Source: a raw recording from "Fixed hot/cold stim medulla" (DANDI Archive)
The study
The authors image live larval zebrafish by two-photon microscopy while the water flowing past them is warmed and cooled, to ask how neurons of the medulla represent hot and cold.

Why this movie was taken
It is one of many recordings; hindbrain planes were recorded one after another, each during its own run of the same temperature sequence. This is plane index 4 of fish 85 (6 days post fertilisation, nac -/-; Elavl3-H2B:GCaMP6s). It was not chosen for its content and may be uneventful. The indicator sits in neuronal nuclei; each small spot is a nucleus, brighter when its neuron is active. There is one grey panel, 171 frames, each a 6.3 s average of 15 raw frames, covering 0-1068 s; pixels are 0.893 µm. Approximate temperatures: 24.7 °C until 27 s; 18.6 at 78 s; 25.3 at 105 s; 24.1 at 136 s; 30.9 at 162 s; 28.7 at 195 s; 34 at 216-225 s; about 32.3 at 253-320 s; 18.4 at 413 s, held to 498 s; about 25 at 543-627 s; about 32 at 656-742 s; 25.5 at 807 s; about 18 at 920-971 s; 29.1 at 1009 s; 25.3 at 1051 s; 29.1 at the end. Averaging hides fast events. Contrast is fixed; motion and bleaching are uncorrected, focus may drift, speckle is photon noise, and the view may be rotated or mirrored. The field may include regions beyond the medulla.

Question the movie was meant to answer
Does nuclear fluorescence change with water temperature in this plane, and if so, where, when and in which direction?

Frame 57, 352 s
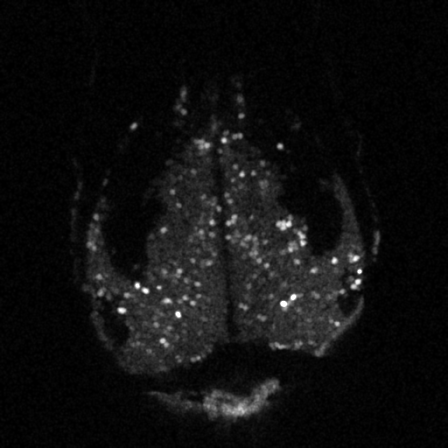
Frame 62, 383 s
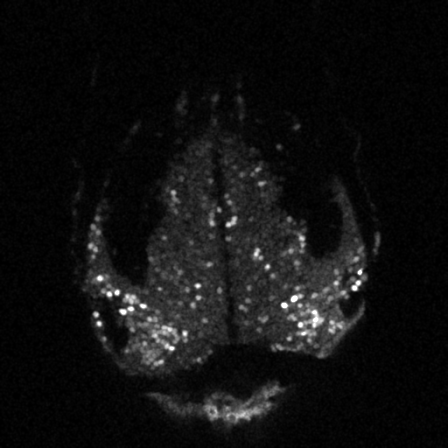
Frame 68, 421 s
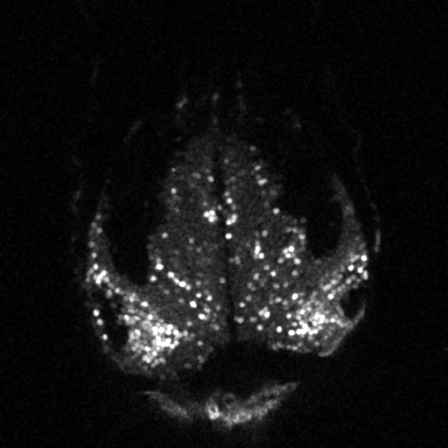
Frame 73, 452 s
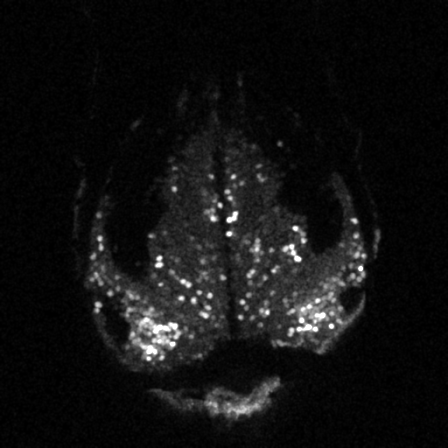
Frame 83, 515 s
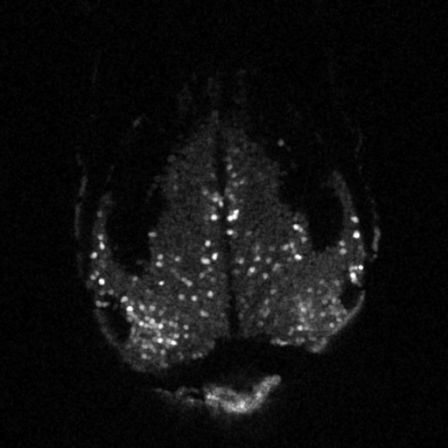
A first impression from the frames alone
A nuclear pair stays lit through hot holds and the following cooling, but not at the same temperatures on rewarming. Frames: a pair at nearly the same place by eye is bright at 239 s and 302-396 s, and again about 697-880 s, outlasting the oblique bands both times. It is also visible at 25-57 s. It is not conspicuous at 119-151 s, 515-609 s or 1011 s, although those times include similar temperatures. Inference: these neurons may carry thermal history or falling temperature, keeping a signal across the gap between loss of warm drive and onset of cold drive. The notes say only that they outlast the bands. They light during hot holds, so simple cooling-rate coding does not fit. Focus differs between cooling and rewarming and could mimic this hysteresis.

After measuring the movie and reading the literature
One hindbrain neuron's brightness depends on temperature direction
In one recording, one zebrafish hindbrain neuron (about 1 of 267 nuclei tested) was bright in hot water and while water cooled but dark when it rewarmed through the same temperatures, a difference that survived matching for focus but did not clearly repeat in five other recordings.

The claim kept is narrow: one nucleus, A, of 267 detected in this plane is bright in hot water and in cooling water, but dark when the water rewarms through the same temperatures. Ten of 267 meet a looser rule, most weakly, and the population leans the other way, 43 brighter on rewarming against 18 on cooling. None of five other movies clearly repeats it. The decisive tests could not be run: one temperature reached from both sides in focus, tissue temperature, and swimming.

The reader's pair is two different cells about 11 µm apart. A is strong in the hot hold and through most of cooling. B is modest in heat, peaks in cooling and stays partly on in the cold.

Focus made part of the observation. The bright tissue behind the brain gives a depth gauge, which follows temperature rate with a delay of roughly 50 s. During much of the 25 °C hold, and around 125-138 s and 1017-1049 s, the imaged plane lay elsewhere and A was dark at any temperature. Those dark epochs, some used by the reader, say nothing about the neuron.

Within one depth band, though, the asymmetry of A persists in four of four temperature bins without overlap: 0.09 on warming against 0.60 on cooling at 20.5-23 °C, and 0.07 against 0.64 at 23-25.5 °C. With local tissue texture, 11 of 11 rewarming frames are dimmer than their matched cooling frames, but only 7 of 11 are tightly matched, and the third rewarming is not. Averaging over 6.3 s and indicator decay are too short to explain 80-150 s of persistence. Uncorrected depth or tilt remains a small possibility.

The reader's explanation needs correction. A is already at 0.39 in undisturbed 25 °C water and reaches about 0.6 in the first cooling, so prior heat is not required. A slow average of temperature opposed by current temperature predicts held-out cycles with R2 0.82, against at most 0.55 for time-shifted temperature. But time constants from 10 to 60 s fit equally, the third cooling fades earlier than the first, the model was chosen after seeing the data, and its best fit elsewhere is a cold cell. Heat plus cooling-rate inputs do less well for A (0.59) and better for B. Mechanism is untested.

Slow heating, slow cooling and integrating neurons are already described in larval zebrafish (PMC10310322). What remains is one new example, so I score it modestly. A focus-locked recording with tail tracking, holding 25 °C after 32 and after 18 °C, would settle it.

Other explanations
1. Two inputs, hot above 30 °C plus cooling rate (30% for A, preferred for B). FOR: CV R2 0.59 for A and up to 0.57 for B; fits the first cooling. AGAINST: lower than 0.80 for A; does not give 0.39 at steady 25 °C (3 frames only). Only a few versions were tried.
2. Focus. It certainly made part of the observation (546-596 and 1017-1049 s). As cause of the whole effect, 10%. FOR: gauge follows temperature rate with about 50 s delay (rho 0.74); local match is poor for 4 of 11 rewarming frames. AGAINST: 7 of 11 well matched and still dark. Tilt at A is not excluded.
3. Swim or arousal state (about 5-10%). Not testable, no behaviour in the record.
4. Fish temperature lagging the sensor. Not measured; could inflate limb differences, since low-pass temperature alone reaches 0.71. AGAINST: A brightens from 0.38 to 0.70 while the first cooling runs, opposite to a simply delayed warm cell.
5. Indicator decay (under 3%): 79% of 165 active nuclei show an in-plane fall from 70% to 30% within two frames, 13 s; A lasts 80-150 s into cooling.
6. Different nuclei at the spot (under 3% for A): centroid constant to about 1.3 px.
7. Averaging or display: 6.3 s averages cannot make an 80-150 s difference; fixed contrast and gamma were undone. A single optical plane, uncorrected in depth, could, and is rival 2.

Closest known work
PMC10310322 (opened, passages; eLife 2023, MINE): nearest. Same animal; neurons grouped by temperature receptive field, including heating and cooling over slow timescales (clusters 1 and 4, enriched in forebrain); cites the group's earlier findings of rate-of-change neurons and neurons consistent with integrating temperature fluctuations. What is left as new: one hindbrain nucleus whose state at 20-31 °C depends on direction of approach, active in hot holds as well as cooling. The passages read do not show that.
PMC12151342 (opened, passages): zebrafish temperature and behaviour, 25-28 °C, mixed-selectivity neurons; bears on the motor-state rival only.
PMC10624821 (abstract only): Drosophila thermosensory ON responses independent of direction; different animal, faster.
The 2018 and 2019 studies cited by MINE were not found here and not read.

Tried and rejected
Depth alone (CV R2 0.00). Low-pass temperature alone (30 s 0.55; 60-120 s 0.71). Cooling rate alone (at most 0.28). Contralateral counterpart: 121,307 (hot 0.24, cool 0.28, rewarm -0.04) shares the asymmetry weakly and transiently; no clear mirror of A. Threshold hits (8 of 223 in the main movie vs 0 opposite) were not used: most are hot cells with a short tail and the 25 °C warm limb there is out of focus (texture similarity 0.28 between limbs). Thermal lag of the fish and behaviour could not be measured.

